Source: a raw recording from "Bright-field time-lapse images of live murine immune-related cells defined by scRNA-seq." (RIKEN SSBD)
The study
The depositors filmed single live mouse cells, then isolated each with an automated cell picker and assigned its type by single-cell RNA sequencing. One set covers three cell lines (T cell, leukemia, hematopoietic progenitor); the other covers primary CD4+ T, CD8+ T and B cells from blood.

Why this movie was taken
It is one of many recordings pairing a live cell's appearance with its sequenced type. This cell was assigned to the hematopoietic progenitor line; the lines were apparently imaged as a mixture (inferred from the file name). Greyscale bright field, one focal plane, 20x objective, inverted microscope. There is no reporter: brightness is optical contrast and depends on focus. 30 frames, 1 min apart, 0 to 29 min. The field is a 32 x 32 µm crop, enlarged 4x to 0.08 µm per pixel, with fixed contrast and no frames dropped or averaged. The crop appears re-centred on the cell in each frame (inferred), so travel across the dish cannot be read. No treatment or stimulus is recorded; medium, temperature and substrate are unknown.

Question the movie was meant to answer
What do the outline, shape and internal texture of this cell look like over 29 minutes, and do they change?

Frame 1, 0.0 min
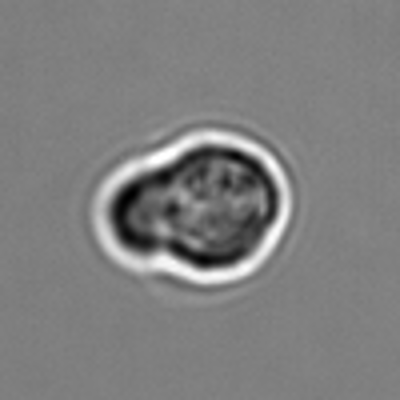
This hematopoietic progenitor has broken its round symmetry: a main body about 10 µm across carries one broad, blunt lobe on one side, joined through a shallow waist, for a total length of about 13-14 µm. In suspended blood cells generally, an actomyosin cortex under the plasma membrane keeps the cell near-spherical. A local change in that balance, by actin polymerisation, cortical weakening or contraction elsewhere, lets cytoplasm bulge outward as a lobe or, in a migrating cell, lets the rear drag as a uropod. A large nucleus normally fills most of such a cell, leaving a thin layer of organelle-bearing cytoplasm.

Here the main body holds a mottled, granular interior that probably combines nucleus with overlying organelles and vesicles, while the lobe looks smoother, suggesting mostly cytoplasm. The continuous, sharply refracting edge argues for an intact membrane, and nothing suggests lysis. One frame cannot say whether the lobe is a leading protrusion, a trailing uropod or a large bleb; unequal division or a small attached neighbour is less likely, since no boundary clearly crosses the waist.

With no stimulus recorded, the following minutes test whether this polarity is stable or continually remodelled, and whether the interior reorganises with it.

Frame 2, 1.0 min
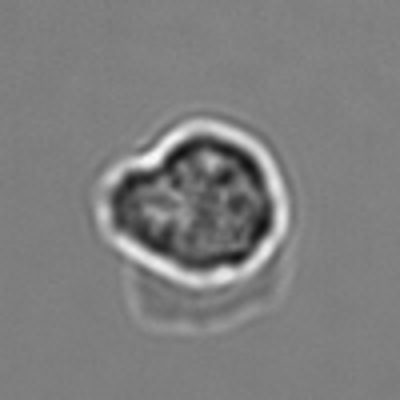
The progenitor has pushed out a broad, thin sheet from one flank, most likely a lamellipodium. Within a minute it reaches about 3.5-4 µm beyond the body along a front some 12-13 µm wide. Its faint contrast means it is far thinner than the body, and its wide, slightly angular margin fits a branched-actin network pushing the membrane better than a pressure-driven bleb, which would usually be rounder and more refractile. In other leukocytes, Arp2/3-driven sheets advance at several µm per minute, so this speed is plausible. Whether the sheet grips the substrate cannot be seen.

The lobe has become smaller and more angular, and the waist on the sheet's side has straightened, so the cortex is being remodelled there too. The sheet lies at a steep angle to the lobe-body axis, making the lobe a less convincing front. Granular material now also fills the lobe, weakening my earlier reading of mostly smooth cytoplasm; organelles may have flowed in, though a focus shift could contribute.

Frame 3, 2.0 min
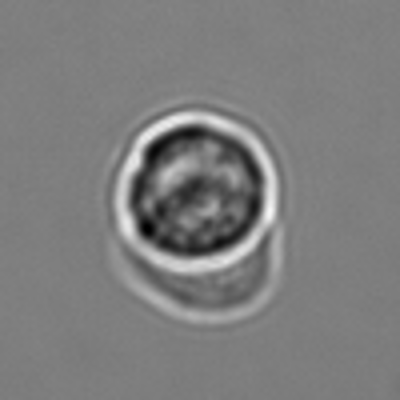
The progenitor has pulled its side lobe back into the body and rounded up within a minute, while keeping the broad protrusion on its flank. The waist is almost gone, and the body is now nearly circular at about 11 µm. Cortical actomyosin tension probably drew the lobe in, so it was a transient bulge rather than a stable uropod.

The protrusion still reaches about 4 µm, but its angular front has become a smooth arc with a stronger edge, and faint texture now shows inside. Its margin may have thickened or lifted, with some cytoplasm entering. This rounder form makes a bleb-like, pressure-driven contribution more plausible than I allowed, though a thin actin sheet still fits its low contrast; focus could also strengthen the edge.

Fine granules now lie mostly in the half of the body facing the protrusion, opposite a smoother region that may be nucleus. Organelles may be repositioning, or the rounding cell may have rolled.

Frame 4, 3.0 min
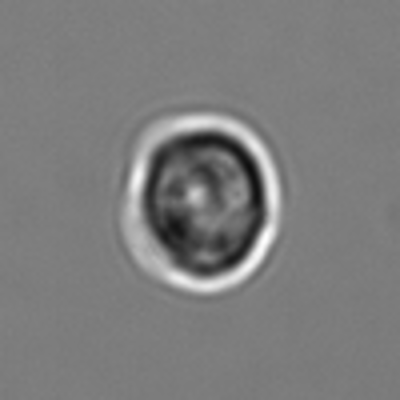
The progenitor has lost most of its broad flank protrusion within a minute, either by pulling it in or by moving its body forward into it. Only a pale, smooth crescent about 1-2 µm wide remains, toward one side of the former sheet. The body has lengthened by roughly 10% along the axis toward the lost sheet, while the cell's total length has fallen by 2-3 µm. That fits partial filling by cytoplasm combined with retraction, probably through actin disassembly and myosin-driven cortical tension. Because the crop follows the cell, I cannot separate advance from withdrawal, and rolling could also hide the sheet above or below the body.

So far the lobe and the sheet have each lasted only a few minutes, which favours continual cortical remodelling over stable polarity. The fine granules have given way to coarser, softer patches around a bright central spot; a focal shift or rolling could explain this as readily as organelle movement, so it weakens my suggestion that granules were gathering toward the protrusion.

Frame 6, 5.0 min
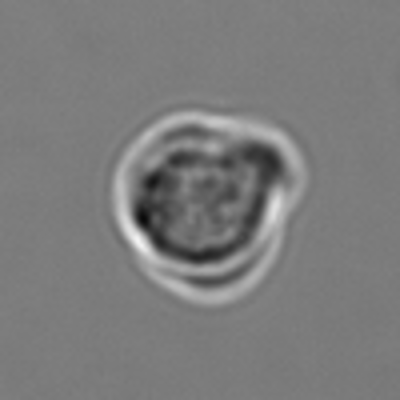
The progenitor is now protruding at several sites at once, so its cortex is giving way or pushing out locally around much of the rim. By 4 min it had lengthened, with a blunt cap about 3 µm high at one end and a shallow, pale crescent at the other. A minute later the crescent is sharply outlined and about 2 µm deep. A second shallow rim covers the opposite side, and a blunt lobe beside it contains dark material, probably organelle-bearing cytoplasm pushed into it.

The smooth outer arc, with the body's old edge still visible beneath the crescent, fits a bleb: membrane lifts off, and the former cortex stays behind until a new one forms. An actin sheet overlapping the body could look similar, but my early preference for a lamellipodium is now weaker. The coarse internal pattern kept its layout from 3 to 4 min while fading, so the cap and first crescent grew without a large roll. From 4 to 5 min the interior no longer settles this, and one-minute sampling cannot tell new protrusions from one travelling round the rim.

The central bright spot dimmed in place and was gone by 5 min, favouring a focus effect. The body has not visibly shrunk or broken up, so apoptotic blebbing has little support.

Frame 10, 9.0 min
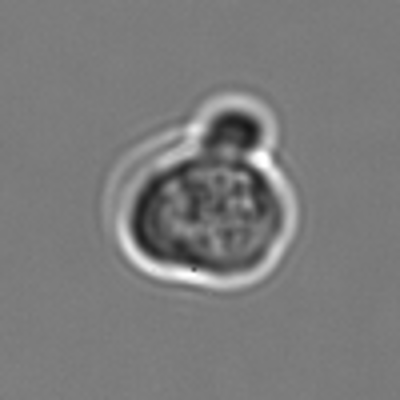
The progenitor has turned the blunt lobe into a distinct knob, squeezed off from the body by a narrow neck. The lobe pushed outward by 6 min, became a finger with a dark tip by 7 min, and was rounded and pinched at its base at 8 and 9 min. Local actomyosin contraction at the neck could do this; in migrating T cells, Rho signalling, which activates myosin, is required for uropod extension (PMC2808253). Its continuity with the body argues against an attached neighbour, and its dark contents are probably dense cytoplasm and organelles. Because this lobe has lasted at least four minutes, my earlier case against stable polarity is weaker.

The thin rims come and go around it. The 5 min crescent was gone or filled by 6 min while the rim on the opposite side lingered; another appeared beside the finger at 7 min, and by 8 min that flank held a dense band outside a curved inner line, as if cytoplasm had filled it. By 8 min a long rim had also opened along the other flank, and it persists, shorter, at 9 min. The knob has meanwhile swung about 50° round the body since 7 min. The internal texture seems to turn with it by a similar angle, which favours the whole cell turning over the knob sliding along the cortex. Without visible travel, I cannot call it a trailing rear.

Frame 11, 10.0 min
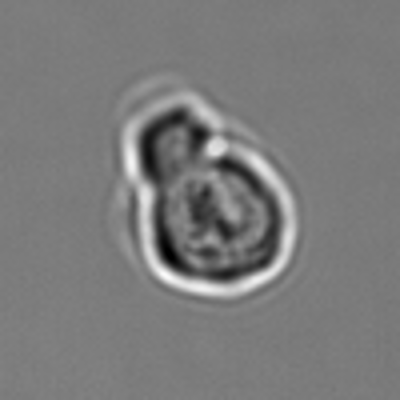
The progenitor has reopened the narrow neck, and the knob has become a broader, angular lobe about 5-6 µm across. Its base has widened from roughly 3 to 5 µm, with a sharp cleft left on only one side. If local actomyosin contraction pinched the neck, it has probably relaxed or been overcome by cytoplasm pushed outward. The body has meanwhile rounded from about 12 by 10 µm to nearly 11 by 10 µm, which fits contraction there driving material into the lobe, though a rolling cell would also show a different profile.

The lobe has swung on by nearly another 50° and now lies where part of the flank rim was, so it may have merged with that rim as cytoplasm filled it. Faint remnants persist along the flank, and another thin edge lies beyond the lobe's tip. The lobe's paler centre supports continuity with the body. Coarse dark patches in a rounded central region could be nuclear, but focus could also produce them.

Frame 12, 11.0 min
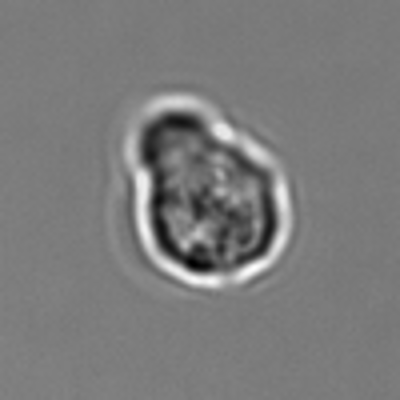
The progenitor is drawing its lobe back into the body, continuing the reopening of the neck. The base has widened by about another 1 µm, the deep cleft is now a shallow notch, and the whole cell is about 1 µm shorter. The angular tip has become a smooth arc, which fits cortical tension rounding the lobe as its cytoplasm rejoins the body. The flank beside the notch has flattened, so the cortex there is being reshaped too, perhaps by local contraction. The knob therefore was not a lasting uropod, and the case for stable polarity weakens again.

The thin edge beyond the tip has disappeared, but the flank opposite the notch still carries a very faint rim. It now runs continuously from the lobe toward the far end and reaches about 2 µm beyond the body, so the cell keeps a thin sheet or early bleb there while the lobe goes in. Mottled texture now runs from the body into the lobe's base without a clear boundary, supporting shared cytoplasm. The rounded central region has lost its definition, so my tentative nuclear reading is less secure; rolling or focus could explain this as well as organelle mixing.

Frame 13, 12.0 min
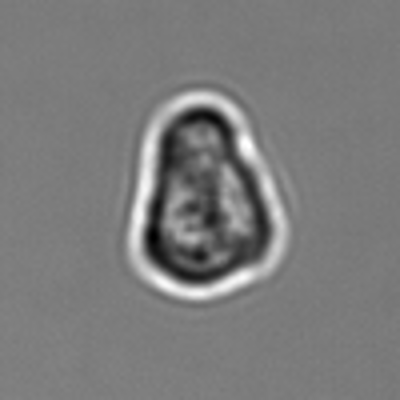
The progenitor has merged its lobe and body into one smooth pear shape, so the lobe has been absorbed into a cell-wide taper more than simply drawn in. The lobe end keeps its width of about 5-6 µm, but the notch is now a faint kink and the body's shoulders have narrowed toward it. The cell keeps its length of about 14 µm and its broad end is still about 10 µm across. Cortical contraction along the shoulders, pushing cytoplasm toward the narrow end, would fit; a rolling cell presenting another profile could look similar. The narrow end has swung back by about 30°, against the lobe's earlier direction, and the texture may have turned with it.

The faint flank rim has gone, through withdrawal or filling. A blunt corner beside a shallow dent now breaks the curve of the broad end, so cortical tension is probably uneven there too. My last note's expectation that the lobe would rejoin a rounding body was only partly right: elongation persists while its form changes.

Mottled texture still runs into the narrow end, supporting shared cytoplasm. The pale patches flanking a dark axial streak could be lobed nucleus or organelles, but focus prevents a firm identification.

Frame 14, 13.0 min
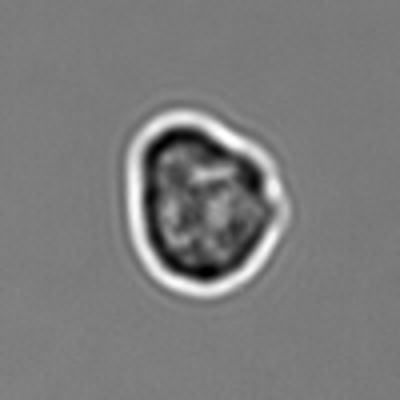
The progenitor has pulled its narrow end back into the body, giving up the pear shape for a compact, lopsided form. It has shortened by about 1.5 µm to nearly 13 µm, and the former taper has broadened while the widest part stays near 10 µm. Redistribution of cytoplasm under cortical tension would explain this without any obvious loss of cell size. The elongation I described as persisting at 12 min is therefore ending.

The rounding is uneven. One flank has swelled into a dark-edged shoulder, set off from the old narrow end by a shallow dent, and beside it the cell comes to a small, low-contrast point. Cytoplasm probably pushed out where the cortex was weaker; the point could be a thin actin-based protrusion or a small bleb. It may also be the earlier blunt corner carried round by rolling, which one-minute sampling cannot exclude.

The dark axial streak has broken into scattered patches, with a short pale bar near the shoulder. Organelle rearrangement, rolling or focus could each do this, so the streak gives little support for a lobed nucleus.

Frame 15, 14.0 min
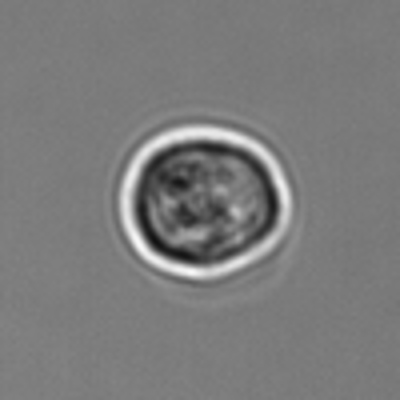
The progenitor has finished taking in its shoulder and point and is now a smooth, near-round oval. Measured inside its refractile edge, it has shortened from nearly 13 to about 11.5 µm, while its width stays near 10 µm. The dent has gone and the edge is more even, so cortical tension has probably equalised round most of the cell. The long axis has turned by a large angle, through reshaping or rolling, so the cell keeps no fixed axis.

One side remains flatter, and a very faint arc now lies about 2 µm outside it. The arc sits well beyond the single optical fringe that follows the rest of the outline, so it is probably a new thin protrusion, either a sheet or an early bleb.

The coarse patches and pale bar have given way to finer granules, a dark spot near one flank and a smoother region opposite. Organelles may have redistributed, but rolling or focus could also explain this, so the nucleus remains unidentified.

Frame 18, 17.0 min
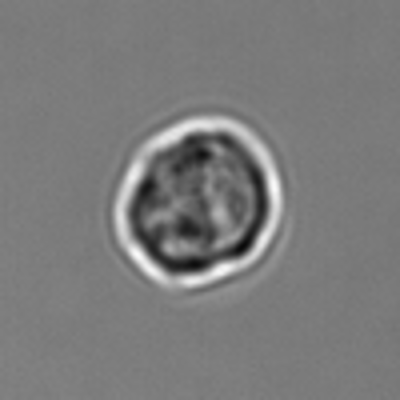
The progenitor stays compact, but its cortex keeps working locally, so the even tension I inferred at 14 min was brief. A blunt corner appeared by 15 min. At 16 min that flank carried a small point beside a dent, and by 17 min the point had flattened and the rim had become scalloped, with another shallow dent on the opposite side. Patches of actomyosin contraction alternating with weaker cortex could produce this; small actin-driven pushes or rolling are alternatives. The cell stays about 11-12 µm long and forms no large lobe, so this activity is weaker than the earlier knob formation.

The faint outer arc persists but keeps shifting. It lies close against the cell at 15 min, has moved round to a neighbouring flank by 16 min, and reaches outward near its first site again at 17 min. A thin sheet that is repeatedly remade would fit; free-standing sheets of neutrophil-like cells last only about a minute each (PMC5614560).

A compact dark body, probably a vesicle or granule, lay just under the membrane at 15 min, then blurred into broader patches. A smoother region edged by a pale inner arc at 16 and 17 min could be nucleus, but changing focus leaves this tentative.

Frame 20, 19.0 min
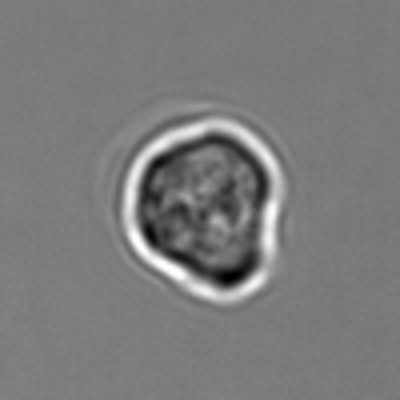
The progenitor has lost its compact form and built another lobe, so the quieter spell from 14 to 17 min was a pause rather than a settling into roundness. By 18 min it had tapered to a blunt end about 5-6 µm across, and the faint arc that had lain on that side had gone. By 19 min that end had become an off-centre lobe, with one flank drawn inward and the other nearly straight, and the body had lengthened by about 1 µm along this axis. Cortical contraction along these flanks probably squeezes cytoplasm into the lobe; rolling could account for some of its apparent shift.

A faint crescent now reaches about 2 µm beyond the body roughly opposite the lobe. It was absent at 18 min and is broader than the fringe elsewhere, so it is probably a thin sheet or early bleb. A thin front opposite a contracted rear would suit a migrating leukocyte, but one frame cannot establish polarity.

A dark patch under one shoulder at 18 min has gone, and the darkest area now lies at the lobe's tip. Organelle movement, edge curvature or focus could explain this.

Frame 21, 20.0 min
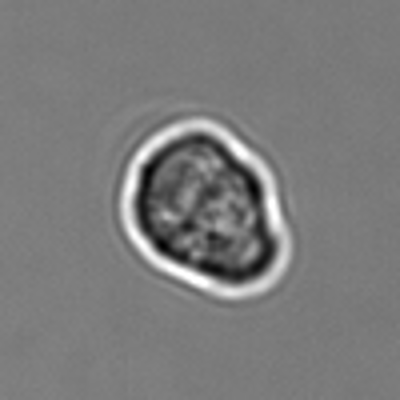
The progenitor is keeping its new lobe and broadening it into a rounded end about 6-7 µm across, while the cell lengthens slightly to about 13 µm. Pale granular texture now extends into the lobe and the dense dark tip has become an even rim, so cytoplasm with organelles has probably flowed in, although a focus shift could contribute.

The lobe has swung roughly 25° round the cell. Its notch persists on one flank but lies nearer the tip, a second shallow dent has formed farther up that flank, and the opposite flank stays almost straight. Uneven cortical contraction along the dented side could steer cytoplasm this way, and a partial roll could add to it.

The crescent survives but is fainter, and the lobe now lies almost directly opposite. This modestly strengthens the front-rear reading from 19 min, but earlier axes lasted only minutes, and without visible travel migration remains unproven.

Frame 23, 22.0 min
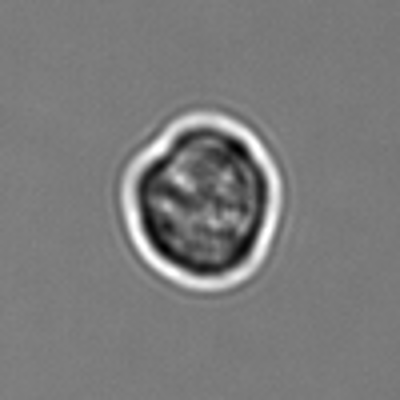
The progenitor has taken its lobe back in and raised a shallow cap at roughly the opposite end, so its front-rear arrangement has not lasted. At 21 min the lobe still stood out, but a sharp cleft cut into its formerly straight flank while the older notches on the other side smoothed or shifted. This suggests actomyosin contraction moved to the straight flank, and that the one-sided contraction I proposed at 20 min was temporary. By 22 min cleft and lobe had gone, leaving an egg-shaped cell about 11-12 by 10 µm, with a new dent setting off the cap.

The pale crescent had disappeared by 21 min, through withdrawal or filling by the body, further weakening the migrating-cell reading. Cytoplasm pushed from the absorbed lobe may have formed the cap, but rolling could have carried the cleft round instead.

A compact dark spot, perhaps a vesicle, showed only at 21 min. The smoother region under the cap, edged by a pale arc, could be nucleus or simply changed focus.

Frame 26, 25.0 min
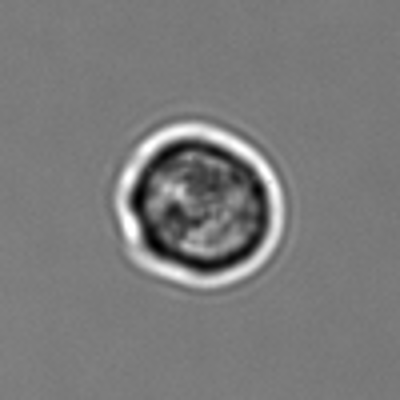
The progenitor rounded up, deformed and rounded again within three minutes, so its cortex evens out briefly without settling. By 23 min it had absorbed the cap and dents and become a smooth near-circle about 10.5 µm across, as expected if cortical tension equalised. By 24 min two blunt corners flanked a nearly straight, slightly indented side, and the cell had lengthened to about 12 µm. Local actomyosin contraction could flatten that side and push cytoplasm into the corners. At 25 min it is compact again at about 11 µm, but a small dent on the opposite flank borders a shallow, pale rim, probably a new bleb or thin sheet. Rolling could contribute to these changes in outline.

A dark patch stays on one side from 23 to 25 min, compact at 24 min, then lying deeper and less distinct. It shifts by roughly 30° round the cell's centre over these two minutes, and the surrounding texture seems to turn the same way. If it is one structure, perhaps a vesicle or organelle cluster, the cell or its contents are turning slowly within the plane. That argues against a large tumble and, being so slow, still favours true reshaping. The nucleus still cannot be identified.

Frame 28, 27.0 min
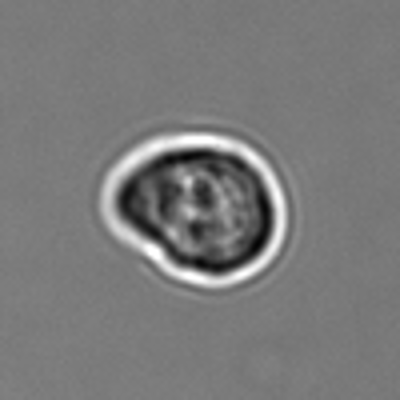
The progenitor replaced one protrusion with another on roughly the opposite side, so its long axis persisted for these two minutes while the bulging end switched. By 26 min the 25 min dent and pale rim had smoothed away, while a broad bulge beside a shallow concavity lengthened the cell to about 12 µm. By 27 min that bulge had flattened into a round end, and the other side had tapered into a blunt lobe with one flank drawn inward, giving nearly 13 by 10 µm. Local actomyosin contraction at the rounding end and the indented flank could push cytoplasm toward weaker cortex there, much as I proposed at 22 min.

The most distinct dark patch, probably an organelle cluster, lies about 1.5 µm farther along at 27 min, roughly 40° round the cell's centre and in the same sense as the earlier drift. If it is the same structure, the contents are still turning slowly. Such a turn is far too small to carry the bulge to the opposite side, which favours reshaping, although a tumble out of the plane is not excluded. The lobe is less textured than the body, so coarse contents may lag behind. Pale inner arcs in the round end could mark a nucleus, but focus leaves that uncertain.

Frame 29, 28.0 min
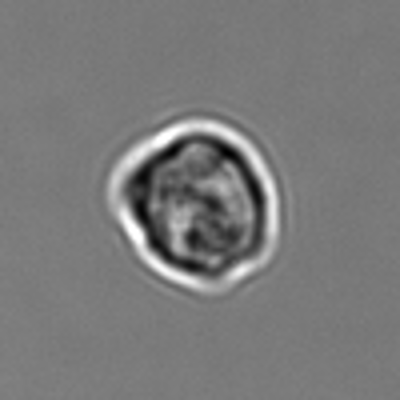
The progenitor has drawn most of its blunt lobe back in and spread its bulging over several sites, so the cell is less elongated than at 26-27 min. Within a minute it shortens along the old axis from nearly 13 to about 12 µm and widens across it from about 10 to 11-11.5 µm. The lobe survives as a low corner, the flank beside it has swollen into a rounded shoulder, and a new dent sets off another corner on the far side. Several small patches of actomyosin contraction, with cytoplasm pushed out between them, would explain this angular outline; a partial roll could contribute.

A thin pale line crosses the base of the old lobe, with the coarse texture on the body side. This supports my suggestion that coarse contents lag behind, although the line could be nuclear edge, former cortex or a focus effect. One dark patch lies near its earlier position, but the others have rearranged into an oblique streak, so the texture does not show whether the slow turning continued.

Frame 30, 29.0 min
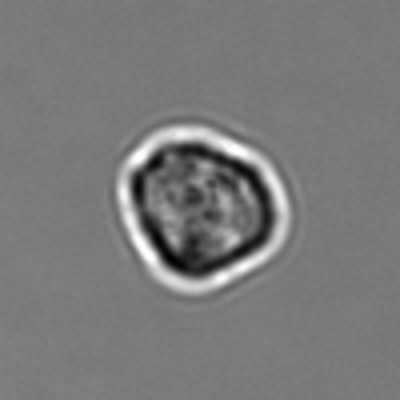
The progenitor has absorbed the last of its lobe and spread its deformation into a blunt, rounded polygon of about 12 by 10.5 µm. The dent on the far side has opened into a nearly straight flank ending in a broad corner, while the flank beside the former shoulder has flattened. Local actomyosin tension probably still draws in these flatter stretches while cytoplasm fills the corners between them, although a partial roll could contribute.

The pale line at the lobe's base has gone, and mottled texture now reaches close to the membrane there. This fits coarse contents mixing back in as the lobe was absorbed and makes a lasting internal boundary less likely. The oblique streak has given way to smaller dark spots, through organelle movement, rolling or focus, and the nucleus remains unidentified.

Over 29 minutes, this cell repeatedly built and absorbed lobes and rims without keeping an axis or obviously losing size. That favours a live, continually remodelled cortex over stable polarity; whether it migrated remains unknown.

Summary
This progenitor behaves as a pressurised cell inside a contractile shell. Where the cortex weakens or actin pushes, the edge bulges; where tension returns, the bulge is absorbed. Actin and myosin are inferred from other blood cells, since nothing here is labelled.

The cell began with a broad lobe (0 min), put out a thin flank sheet about 4 µm deep by 1 min, and lost most of it by 3 min. Several rims appeared around 5 min. A blunt lobe became a necked knob by 8-9 min, then reopened, merged into a pear shape (10-12 min) and was absorbed, leaving an oval at 14 min. A thin rim lay along one flank from 8 to 11 min, and another shifted round the compact, scalloped cell from 14 to 17 min. A new lobe with an opposite crescent formed at 19-20 min and was gone by 22 min. The cell was nearly round at 23 min, formed another lobe at 27 min, and ended as a blunt polygon of about 12 by 10.5 µm (29 min). The largest lobes and sheets came in the first 13 minutes.

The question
Partly answered. Outline and shape are clear: a continuous edge encloses a body about 10-12 µm across, reaching 14-15 µm with its largest lobe, and its form changes nearly every minute, from lobed (0 min) to knobbed (9 min), lopsided (13 min), capped (22 min) and polygonal (29 min). Near-round forms at 14 and 23 min were brief. The cell shows no obvious loss of size, lysis or fragmentation.

Internal texture is mottled and granular, and its pattern changes. It held still from 3 to 4 min, and seemed to turn slowly within the plane at 7-9 and 24-27 min; otherwise one focal plane cannot separate organelle movement from rolling or defocus. The nucleus was never identified securely. Travel is unreadable, and one cell cannot show what is typical of the line: of two other progenitors in the set, one also formed and lost lobes while the other stayed nearly round.

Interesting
1. The knob's narrow neck closed and reopened (7-11 min). This could be a reversible actomyosin constriction, resembling a short-lived uropod; a leukemia cell in the same set, by contrast, showed a dark-tipped knob in most frames. The reopening is fairly certain; the mechanism is a guess. Myosin and actin reporters at one frame every few seconds, with and without blebbistatin, would test it.

2. Several thin rims left the old body edge visible inside (5, 8-9 min). They could be blebs leaving their former cortex behind, or actin sheets overlapping the body; neutrophil-like cells make free-standing Arp2/3 sheets that last about a minute (PMC5614560). I am moderately confident they are real protrusions, but unsure which kind. Membrane and F-actin labels in 3D, plus Arp2/3 inhibition, would distinguish them.

3. Absorption at one end sometimes accompanied bulging at the other (22, 27 min). Contraction may drive cytoplasm across the cell, coupling the two ends through pressure. Confidence is low: at 27 min the contents seem to have turned too little within the plane to carry the bulge across, but a tumble could still mimic this and one-minute sampling hides the order. Fast volumetric imaging of a tethered cell, with local myosin activation, would show whether contraction comes first.

